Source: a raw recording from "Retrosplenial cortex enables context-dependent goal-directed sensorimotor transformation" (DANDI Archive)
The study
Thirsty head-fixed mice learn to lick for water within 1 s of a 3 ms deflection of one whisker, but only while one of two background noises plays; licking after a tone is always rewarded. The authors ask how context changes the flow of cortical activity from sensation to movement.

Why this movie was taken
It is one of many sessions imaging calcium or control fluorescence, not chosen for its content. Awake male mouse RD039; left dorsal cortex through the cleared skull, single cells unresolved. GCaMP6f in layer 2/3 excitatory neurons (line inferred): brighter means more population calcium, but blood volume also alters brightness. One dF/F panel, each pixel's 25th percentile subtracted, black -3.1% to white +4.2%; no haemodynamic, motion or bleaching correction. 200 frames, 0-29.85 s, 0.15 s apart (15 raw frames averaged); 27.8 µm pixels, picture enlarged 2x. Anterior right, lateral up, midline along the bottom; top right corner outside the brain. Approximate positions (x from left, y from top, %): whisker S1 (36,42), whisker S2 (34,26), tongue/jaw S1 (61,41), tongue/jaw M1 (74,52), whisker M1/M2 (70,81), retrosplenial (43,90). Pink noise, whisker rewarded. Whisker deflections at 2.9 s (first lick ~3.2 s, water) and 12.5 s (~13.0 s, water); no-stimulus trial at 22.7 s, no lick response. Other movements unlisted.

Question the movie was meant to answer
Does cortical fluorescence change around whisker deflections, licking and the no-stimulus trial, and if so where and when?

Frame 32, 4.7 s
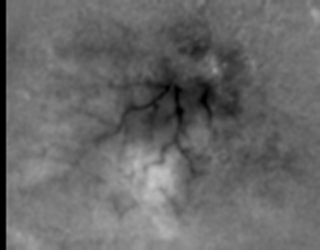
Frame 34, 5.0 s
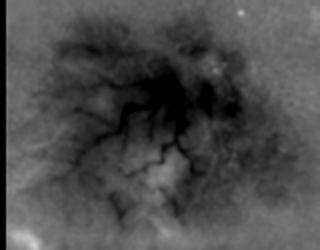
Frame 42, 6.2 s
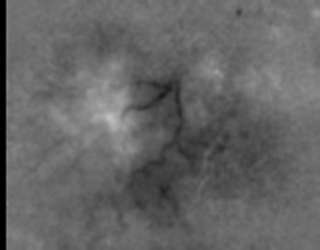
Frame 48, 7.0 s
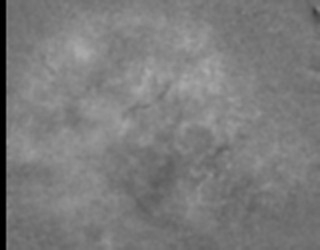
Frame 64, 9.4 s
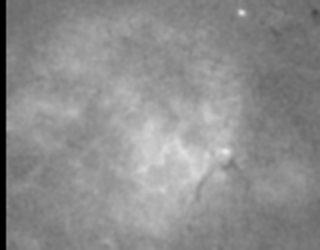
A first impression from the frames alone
Widespread cortical activity and arterial dilation come apart. A near-black arterial tree follows both licking trials (darkest near 5.4 and 14.7 s). The long, broad activity at 18.3-19.5 s is followed by no dark tree in the next 2 s. The 9.6 s medial episode gives only a weak, mainly medial dilation. In other work, dilation follows local activity within about a second, so broad activity should have produced some dilation. The missing tree suggests that licking, drinking, arousal or the particular areas engaged sets vessel calibre more than total layer 2/3 calcium does. The broad event could also be smaller at the sites that control this tree, or the arteries could be less responsive a few seconds after a large dilation.

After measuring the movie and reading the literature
Artery darkening skips broad cortical brightening
In two 30-second clips from one mouse, surface arteries darkened after all seven strong brightenings of a medial patch of cortex, which mostly came with image movement and did not need water, but hardly darkened after three of four broad brightenings that left that patch weak.

What could not be settled comes first. Image motion predicts the artery tree slightly better than medial activity (R2 0.80 vs 0.72 here, 0.79 vs 0.69 in rec_16214561), and in a GFP mouse the same medial patch brightens without calcium before 3 of 3 dips. Movement and local activity cannot be separated, and face video, pupil and a blood channel are not available.

The observation itself stands. Tree contrast fell 1.44 and 1.51 % after the two lick trials and at most 0.28 % after the 17.3-20.1 s wave, whose whole-field integral was larger than theirs though its peak was lower. A response fitted to lick trials with whole-field signal predicts a dilation that did not come.

The wave was strong in posterior and tongue/jaw cortex and weak (0.77 vs about 2 %) in a medial patch, probably limb or trunk S1 by position. Across two clips of one mouse, 7 of 7 strong patch peaks were followed by tree darkening and 8 of 8 dips were preceded by one; 3 of 4 broad brightenings with a weak patch had almost none, the fourth overlapping another event. The patch fit transfers between clips (0.62, 0.66); whole field does so poorly (0.10, 0.49). But the patch model still predicts a 0.61 dip after the wave, too large, whereas motion predicts 0.15.

Licking and water are not needed: dips follow a trial with no lick response, an unrewarded lick and unlisted events. Simple refractoriness is disfavoured but not tested at matched size. So the reader's arousal/movement and 'areas engaged' ideas survive; reward or licking as a necessary cause, and a general decoupling, do not.

Could processing have made it? Averaging 15 frames blurs only 0.15 s. Percentile subtraction sets where zero lies and makes undilated arteries look bright, but cancels in changes. Clipping blackens up to 84 % of tree pixels in the deepest phase, so depths there are unsafe; the missing dilation is unclipped. Uncorrected motion could shift vessel edges, yet the tree peaks 1.5-2 s after motion and its map repeats between clips (r = 0.71). A 30 s excerpt gives few events, and windows in checks were chosen by me. Blood absorption contaminates every 'activity' trace.

PMC8802326 already describes movement-driven, area-selective dilation; weak pyramidal control of arteries, a pupil-linked global component, a 2 s lag and GFP occlusion signals are also published. Source passages read do not treat vessels. What remains is a small example from one mouse.

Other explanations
1. Movement or arousal drives vessels without local calcium (about 45 %, overlapping the main account). For: motion predicts best in all 3 movies fitted (0.80, 0.79, 0.87); lateral tree is not predicted by its own flank (0.29, 0.03, inside null). Against: motion proxy is small before the 1.0 s dip in 561 (0.11 of maximum, clip start) and only 0.29-0.5 of maximum before several other dips.
2. Local activity in the patch's territory with conducted dilation upstream (about 40 %). For: medial tree follows its own flank, R2 0.65 in both clips. Against: GFP brightening of the same patch.
3. Licking, water or reward necessary (10 %). Against: darkening after a trial with no lick response (1.27), an unrewarded lick (1.41), and without a listed event at 1.0 s in 561 and 27.4 s here. Unlisted licks cannot be excluded.
4. Refractory vessels (10 %). Against: in 561 a 1.27 dip follows a 1.07 dip by ~3.6 s; those first dips are smaller than the 1.5 preceding the wave, so this is not a matched test.
5. Wave too weak at its peak or in the controlling tissue: true for the patch (0.77 vs ~2), not for the whole-field integral; contributes.
6. Lick-period brightening partly not calcium: supported by GFP whole-field peaks of 1.98-2.88 %; it makes the calcium matching unsafe.
7. Processing artefact: see full report; unlikely for the tree.

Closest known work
Nearest opened: PMC8802326 (passages), a review: fidgets drive much of spontaneous haemodynamics; movement-driven arterial dilation is blocked by local muscimol; locomotion blood-volume responses shown for limb S1 vs frontal cortex. Same: movement-linked, area-selective dilation without a task need. Left as new: only an example in a whisker-lick task with layer 2/3 signal and a broad event lacking dilation.
PMC7556878 (passages): locomotion dilates limb-S1 arteries; pyramidal manipulation barely changes them, nNOS neurons do. Same: excitatory total need not set calibre. Differs: causal.
PMC4922613 (passages): local plus pupil-linked global haemodynamic components. Differs: visual cortex, no calcium.
PMC9235295 (passages): blood signal follows local firing by ~2.1 s, best for inhibitory units. Same lag.
PMC12119086 (passages): GFP changes rival sensor signals, rise at locomotion onset and track vessel size. Same: non-calcium brightening.
PMC9010417 (abstract): locomotion alters whisker-evoked haemodynamics. PMC7481125 (abstract): retrograde pial dilation. Huo, Smith & Drew 2014 known only from a reference list.

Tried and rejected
First tree mask failed because the array was rescaled twice; redone. The 7.2-9 s and 22.2 s windows of a check gave 'drops' of 0.71 and 1.28 that go against the reading; they are mainly recovery from earlier dilations (measured at window start), and a check gives 0.25 and 0.71. Event rank correlations (patch 0.72, motion 0.67, whole peak 0.34, integral 0.02; n = 11, hand-chosen windows) are descriptive. Whisker S1/S2, PPC and tongue/jaw predict poorly or do not transfer. RSC fits this movie (0.82) and the fit from 561 transfers to it (0.72), but it fits 561 at 0.12 and transfers there at 0.12. Lateral flank fails. Whole field fits this movie at 0.50, above its shift maximum 0.30. Adding whole field to patch adds 0.00-0.01. The claim that the patch is specific to calcium was dropped after the GFP test.

